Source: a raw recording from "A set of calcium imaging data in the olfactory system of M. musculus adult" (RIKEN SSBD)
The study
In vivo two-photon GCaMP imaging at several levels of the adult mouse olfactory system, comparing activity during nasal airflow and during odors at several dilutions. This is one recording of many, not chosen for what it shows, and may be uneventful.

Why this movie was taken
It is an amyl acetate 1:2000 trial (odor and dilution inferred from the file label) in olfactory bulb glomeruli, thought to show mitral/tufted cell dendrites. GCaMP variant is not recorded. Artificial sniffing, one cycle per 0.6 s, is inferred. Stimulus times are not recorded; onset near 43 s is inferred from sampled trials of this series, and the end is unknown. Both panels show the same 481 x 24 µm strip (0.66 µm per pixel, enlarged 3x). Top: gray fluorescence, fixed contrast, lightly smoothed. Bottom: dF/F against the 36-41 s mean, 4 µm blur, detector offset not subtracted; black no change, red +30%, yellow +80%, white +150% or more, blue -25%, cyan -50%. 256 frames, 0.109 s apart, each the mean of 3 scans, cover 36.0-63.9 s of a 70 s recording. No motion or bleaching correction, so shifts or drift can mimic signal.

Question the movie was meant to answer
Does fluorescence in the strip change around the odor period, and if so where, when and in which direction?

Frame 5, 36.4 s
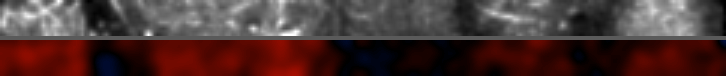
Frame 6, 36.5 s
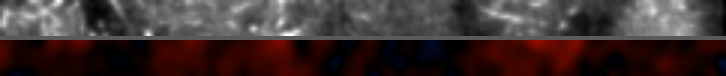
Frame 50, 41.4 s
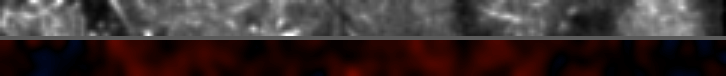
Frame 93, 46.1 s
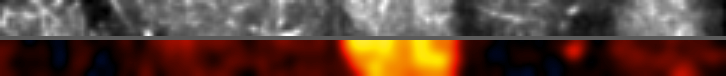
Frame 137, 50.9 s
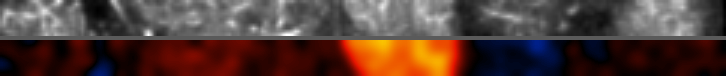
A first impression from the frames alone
The weak, transient responder fires before the strong, sustained one. Seen: at 43.1 s the far bright glomerulus is already clearly raised (notes: rise at 43.0 s, peak 15-19% by 43.7 s), while the middle glomerulus is barely above baseline. By 43.9 s the order of size has reversed and the far one is fading. Established: stronger receptor activation usually gives shorter latency, so a weak early responder is not the simplest expectation. Inference: the far glomerulus may receive high-affinity or airflow-primed input that is then curtailed by inhibition recruited by the middle glomerulus. Alternatively, it may respond to a pressure step from the odor valve. One trial at 0.109 s sampling.

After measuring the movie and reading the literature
Weakly responding glomerulus leads a strong one
In one recording of one odor arrival, a smell-processing unit that responded only weakly brightened about 0.2 seconds before its strongly responding neighbor, and the neighbor's rhythm then stayed offset from it by about 0.3 seconds on all 17 later sniffs measured, but whether this repeats or what causes it could not be tested.

In one odor trial, and one pair of glomeruli, the bright glomerulus at the far end of the strip brightens before a middle one that responds many times more strongly. No odor repeat, blank-valve trial or other dilution was available, so whether this recurs, and why, is untested. Far is up 18% at 43.00 s and 22% at 43.11 s, when middle is at 4% and 9%. After subtracting the pre-odor sniff rhythm, far crosses three noise SDs at 42.93 s and middle at 43.14 s. The 0.21 s lead has a bootstrap interval of 0.16-0.26 s and holds at common 10% and absolute thresholds; at 13% it is lost in 13% of bootstraps. The first reader's fading at 43.9 s is a sniff trough, and the size order reverses by 43.22 s; far's true decay takes seconds.

The pair stay out of step. Middle lags far by 244-358 ms in 17 of 17 non-overlapping odor sniffs, against 16-157 ms in 17 of 17 airflow sniffs. Far keeps its pre-odor phase and middle shifts. I infer that the onset order is the first cycle of a glomerulus-specific sniff phase. Three results weaken that. The odor onset lead is not reliably longer than the airflow onset lead (20% of bootstrap differences at or below zero), and at an absolute threshold airflow gives a 0.12 s lead. Across regions, phase predicts airflow onset order only loosely (r = 0.68). Phase is also known only modulo one 600 ms sniff.

A simple valve-driven flow increase is unlikely: regions twice as flow-sensitive as far fall slightly below their rhythm at 43.0 s. That dip may itself mark disturbed flow. Inhibition from middle is not needed, since far also decays after an airflow step, but middle is active then too, so it is not excluded.

Averaging three scans limits timing to 0.109 s but treats both regions alike, so it should not create a two-frame lead; the unaveraged scans were not available. The excerpt includes seven seconds of baseline. The strip is a single plane 24 um tall, and axial motion was not measured.

The presumed source, Iwata and colleagues 2017, is known to me here only from a reference list. The nearest paper opened, PMC6768483, reports that dorsal-bulb timing is not predictable from amplitude; glomerulus-specific latency and mixed adapting and sustained responses are also published. What remains is one clear new example of a known kind.

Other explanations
(1) Valve pressure or flow step, no odor needed (0.15). Against a simple flow increase: two regions rising 72% and 76% to airflow, against 36% in far, show -14% and -7% residuals at 43.0 s while far rises 13%. For: those regions do dip exactly then, so flow may have been disturbed; a far-only pressure response needs a blank-valve trial.
(2) Far has high-affinity input, curtailed by inhibition from middle (0.1). For: decay while middle stays high. Against: far decays likewise after an airflow step (36% to 3% by 50-55 s), although middle is also activated there (51% peak), so inhibition is not excluded. Published glutamate imaging attributes most mitral/tufted time-course diversity to input. Affinity is untestable at one dilution.
(3) Onset lead unrelated to the later phase offset: odor simply reaches far's sensory neurons first, or middle integrates slowly over two sniffs (its steepest rise is 43.7-43.9 s) (0.15).
(4) Threshold or brightness artefact (0.03): residual SDs are similar and the order holds at common thresholds.
(5) Chance fluctuation (0.04): nothing comparable pre-odor.
(6) Motion or focus (0.03): lateral shift near zero; axial motion not measured.

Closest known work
Nearest, opened: PMC6768483 (passages): sensory-axon imaging; dorsal glomerular odor timing not predictable from response amplitude or clean-air dynamics, though negatively correlated in the lateral bulb. Same: latency and amplitude dissociate; amyl acetate was among the odors. Differs: sensory axons, population correlations. Left as new: only one labeled instance in inferred mitral/tufted dendrites, with an airflow contrast in the same strip.
PMC8059884 (opened, passages): glomeruli given one odor differ in onset latency, some adapt and others sustain; calcium follows glutamate. Differs: no paired airflow step in the passages read.
PMC6397951 (opened, passages): juxtaglomerular onset latencies are glomerulus-specific, spread ~150 ms. Differs: cell type.
PMC6597857 (opened, passages): artificial inhalation, diverse sensory-neuron and mitral/tufted latencies.
PMC5684307 (abstract only): primacy code, concept only.

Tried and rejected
Baseline sniff rhythm alone (template subtraction), lateral motion, saturation and duplicated frames do not account for the order. Withdrawn from my first draft: that nine windows independently showed the lag (they overlapped; replaced by 17 non-overlapping sniffs), and that the long onset lead is tied to odor (odor minus airflow lead not significant). Phase as predictor of onset order across six regions: only r = 0.68. A check failed part-way on a region with no positive response; redone in a check. Literature lookups without a direct match: checks.

